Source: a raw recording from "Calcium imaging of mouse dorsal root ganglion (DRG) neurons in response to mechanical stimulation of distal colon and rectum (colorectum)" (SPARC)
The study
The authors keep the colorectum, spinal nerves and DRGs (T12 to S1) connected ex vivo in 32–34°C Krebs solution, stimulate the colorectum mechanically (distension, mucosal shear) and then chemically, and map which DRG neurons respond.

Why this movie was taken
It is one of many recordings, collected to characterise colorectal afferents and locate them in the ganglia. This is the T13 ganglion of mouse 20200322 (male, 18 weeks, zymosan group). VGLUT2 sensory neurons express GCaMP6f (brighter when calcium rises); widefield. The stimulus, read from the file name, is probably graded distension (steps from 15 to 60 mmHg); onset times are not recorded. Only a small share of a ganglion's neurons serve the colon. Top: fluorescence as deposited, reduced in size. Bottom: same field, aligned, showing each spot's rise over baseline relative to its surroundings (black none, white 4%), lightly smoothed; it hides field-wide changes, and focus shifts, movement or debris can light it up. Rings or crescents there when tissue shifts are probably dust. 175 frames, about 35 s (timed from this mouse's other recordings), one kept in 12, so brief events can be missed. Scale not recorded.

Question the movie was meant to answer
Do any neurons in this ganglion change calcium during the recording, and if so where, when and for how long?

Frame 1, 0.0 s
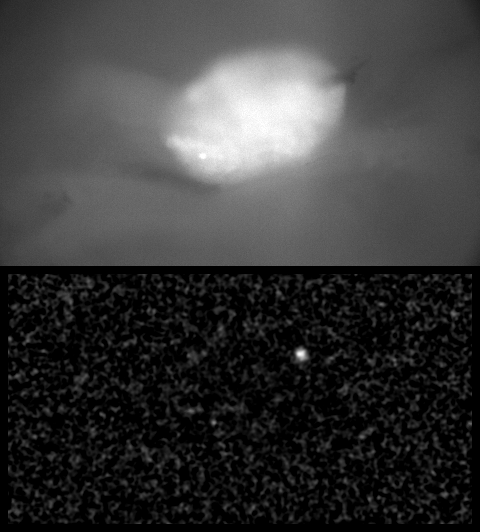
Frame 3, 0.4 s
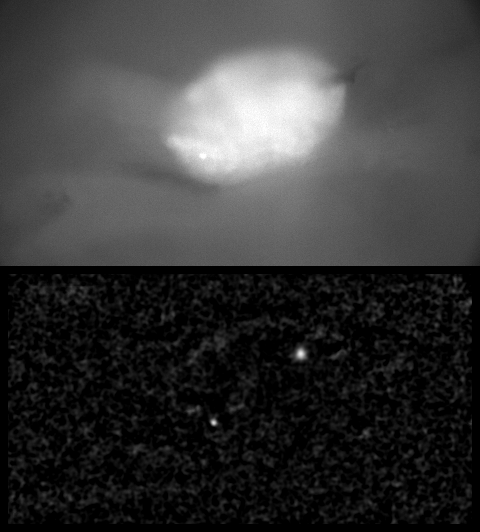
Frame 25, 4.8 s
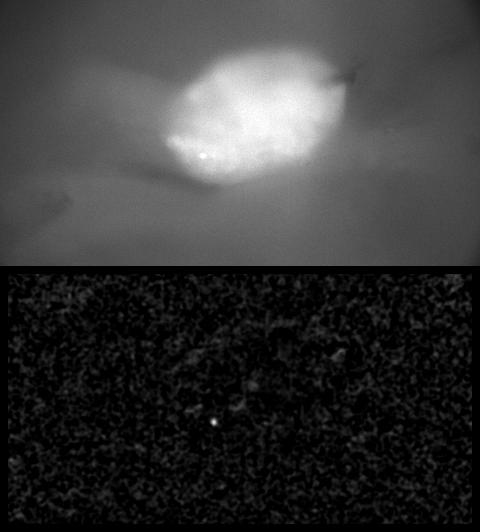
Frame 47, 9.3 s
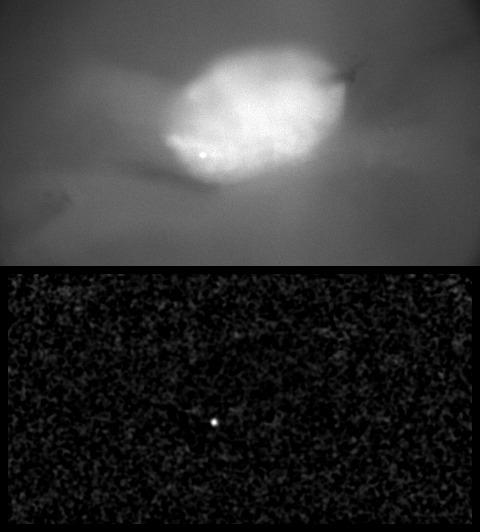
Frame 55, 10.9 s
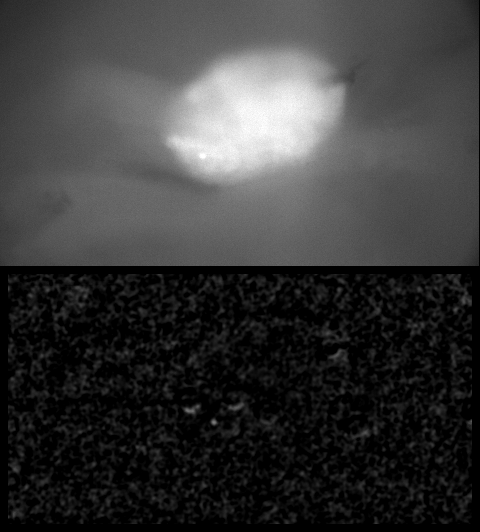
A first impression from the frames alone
The small cell's two long bouts may fall on two earlier, unnoticed steps of a regular stretch cycle. Frames: the two clearest held displacements start near 19.5 and 25.9 s, and the releases near 17.7, 24.2 and 30.7 s are also about 6.4 s apart. Each of the last two holds lasts just under 5 s. Extrapolating the onsets backwards at 6.4 s gives about 13.1, 6.7 and 0.3 s. The paired crescents begin fading together near 13.1 s, so the second hold may start earlier than the 14.7 s in the notes. They also weaken from about 6.8 s and are nearly absent at 7.8 to 9.3 s, before returning from 9.9 s, as a smaller pull toward the reference position could produce. The small cell brightens at about 0.2 s and falls from about 4.8 s, then rises again at 6.8 s and falls by 10.9 s, so its two long bouts begin close to two predicted onsets and last about one hold. Inference: this cell may be a stretch responder that adapts or is lost to view in later steps, which would weaken the conclusion that no cell followed the stimulus. Against it: the grid is fitted after the fact, the return at 9.9 s is earlier than the predicted release near 11.3 s, the weak bout near 12 s is off the onset grid, and silence during the strongest pulls is not typical of a stretch afferent. Spontaneous bursting remains a serious alternative.

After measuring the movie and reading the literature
Small cell's second bout starts with first distension
One small nerve cell had two long bursts, and only the second began as the gut was first gently stretched; the first came with no movement and the three stronger stretches gave no burst, so this recording does not show that the cell follows stretch, and what drives it is untested.

Each filling of the gut tugs on the ganglion. The first reader suggested that a small cell's two early bouts fell on two unnoticed tugs, at 0.3 and 6.7 s, and that it is a stretch-sensitive neuron that later adapts. One half of this holds.

What cannot be tested comes first. There is no pressure or flow log, no unstimulated recording, and no second distension movie in this focal plane. The cause of the bouts is therefore open.

With the cell masked, the tissue is still until 5.9 s, shifts by about one pixel from 6.2-6.7 s, relaxes early, and then makes three larger excursions of 2, 6 and 11 px. The other distension recording of the ganglion shows the same four events. The paper states four 5 s steps of 15, 30, 45 and 60 mmHg, so 6.7 s is probably the 15 mmHg step (inference), and there is no step at 0.3 s.

The cell's signal is real: one footprint for both bouts (r = 0.987), larger than all 102 controls, in a panel without temporal smoothing. Bout 2 rises at 6.8-7.0 s, and the change at step 1 exceeds 191 of 191 controls. But 0 of 3 later steps gives a change beyond controls, and bout 1, at least as large, runs in still tissue. So a bout begins at 1 of 4 steps, and 1 of 2 bouts has a step. Correlation with displacement is -0.47. A single onset this close to any step has about a 7% chance before allowing for the search. Bout 1 was already running when the file starts, so its length is unknown.

The cell is also active in the shear recording of the same plane: 0 of 64 frames above 1.5% before 13 s, 40 of 111 after. Two other spots step up there at about the same time, and 3 of 3 are raised early in the distension movie. That hints at a shared drive such as flow or gut contraction. Against it, only 1 of the 3 rises at the first distension step, 3 of 6 pairwise correlations reach significance, smaller events precede 13 s, and two of the three traces correlate with slow tissue drift. Flow onset is not recorded.

My conclusion covers this one cell in one distension movie: it does not follow sustained stretch. Ongoing or motility-linked firing is the likeliest reading, flow sensitivity next; a response to the first gentle filling alone remains possible at about 20%. The nearest paper, PMC7991386, already describes the protocol, the movement and shear-only afferents; what is left is a single coincidence that needs the lowest step repeated with a pressure log.

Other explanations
1. Ongoing or motility-linked firing; coincidence with step 1 by chance. For: bout 1 precedes movement; late rises also occur in the shear movie without pulls. Against: the coincidence is tight (within about 0.5 s). Needs an unstimulated recording: none available. About 45%.

2. Flow/shear-sensitive (mucosal) cell, perhaps helped by filling at step 1. For: 0 of 64 versus 40 of 111 frames. Against: loosely coordinated trio, earlier small events at 7-10 s, slow drift, no flow log. About 30%.

3. First reader's reading: stretch response at the first step, then adaptation. For: step-1 rise beyond 191 of 191 controls, onset 6.8-7.0 s just after movement at 6.2-6.7 s. Against: 0 of 3 later, larger steps; no step for bout 1; negative overall correlation. About 20% for bout 2 alone; under 5% for both bouts.

4. Loss of focus in later steps. Against: also near zero between pulls and after 31 s (0.12%) with tissue back within about 0.8 px; bright neighbour unchanged. Does not exclude masking during the pulls themselves. About 5%.

5. Motion artefact beside the saturated spot. Against: same footprint, corrected and uncorrected traces agree, bout 1 in still tissue. About 2%.

6. Lamp onset, for bout 1 only. For: the cell and A are raised in frame 1. Against: all three are quiet at the start of the shear movie. About 5%.

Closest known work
Nearest: PMC7991386 (opened, passages). Same: preparation, ganglion level, four-step protocol, step-locked movement, mucosal afferents that answer shear but not distension. Differs: no cell described as active before the first step or only at the lowest step.

PMC6513768 (opened, passages). Same stimuli and class scheme, 791 afferents. Differs: L5-S1 ganglia.

PMC11017743 (opened, passages). Same kind: ongoing DRG activity by GCaMP imaging. Differs: L4, in vivo, GCaMP6s, limb inflammation, lidocaine control.

Left as new: only one cell's timing relative to one weak step, a single unreplicated event.

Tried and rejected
- Border width alone for movement: integer-limited, so combined with residual registration.
- Dust-template amplitude: does not scale above about 4 px; cross-check only.
- The cell in Lyr1 movies: nothing above noise in a different plane; not counted as absence.
- Lyr1_3 as a simultaneous second plane: rejected; dust at the same camera positions and steps 0.6 s earlier, so a separate run.
- A tightly co-active trio driven by flow, claimed in my first draft: weakened by a check (1 of 3 spots at step 1; 3 of 6 pair tests significant) and withdrawn as the main explanation.
- A Lyr1_3 cell at (253,98), one event at about 15-18.5 s overlapping step 2 (1.75% mean, against 0.2-0.3% in steps 3-4): not pursued.
- Processing as the cause: the top panel was used for all cell traces. It shows no temporal smoothing (lag-1 noise correlation -0.04). Keeping 1 frame in 12 cannot create bouts of 20 or more frames but blurs onsets by about 0.2 s and hides brief events. Up to 7 cell pixels clip at 255 at the peak, so bout sizes are lower limits. Integer alignment leaves sub-pixel jumps, which I corrected. The file starts during bout 1, so its true onset and length are unknown.

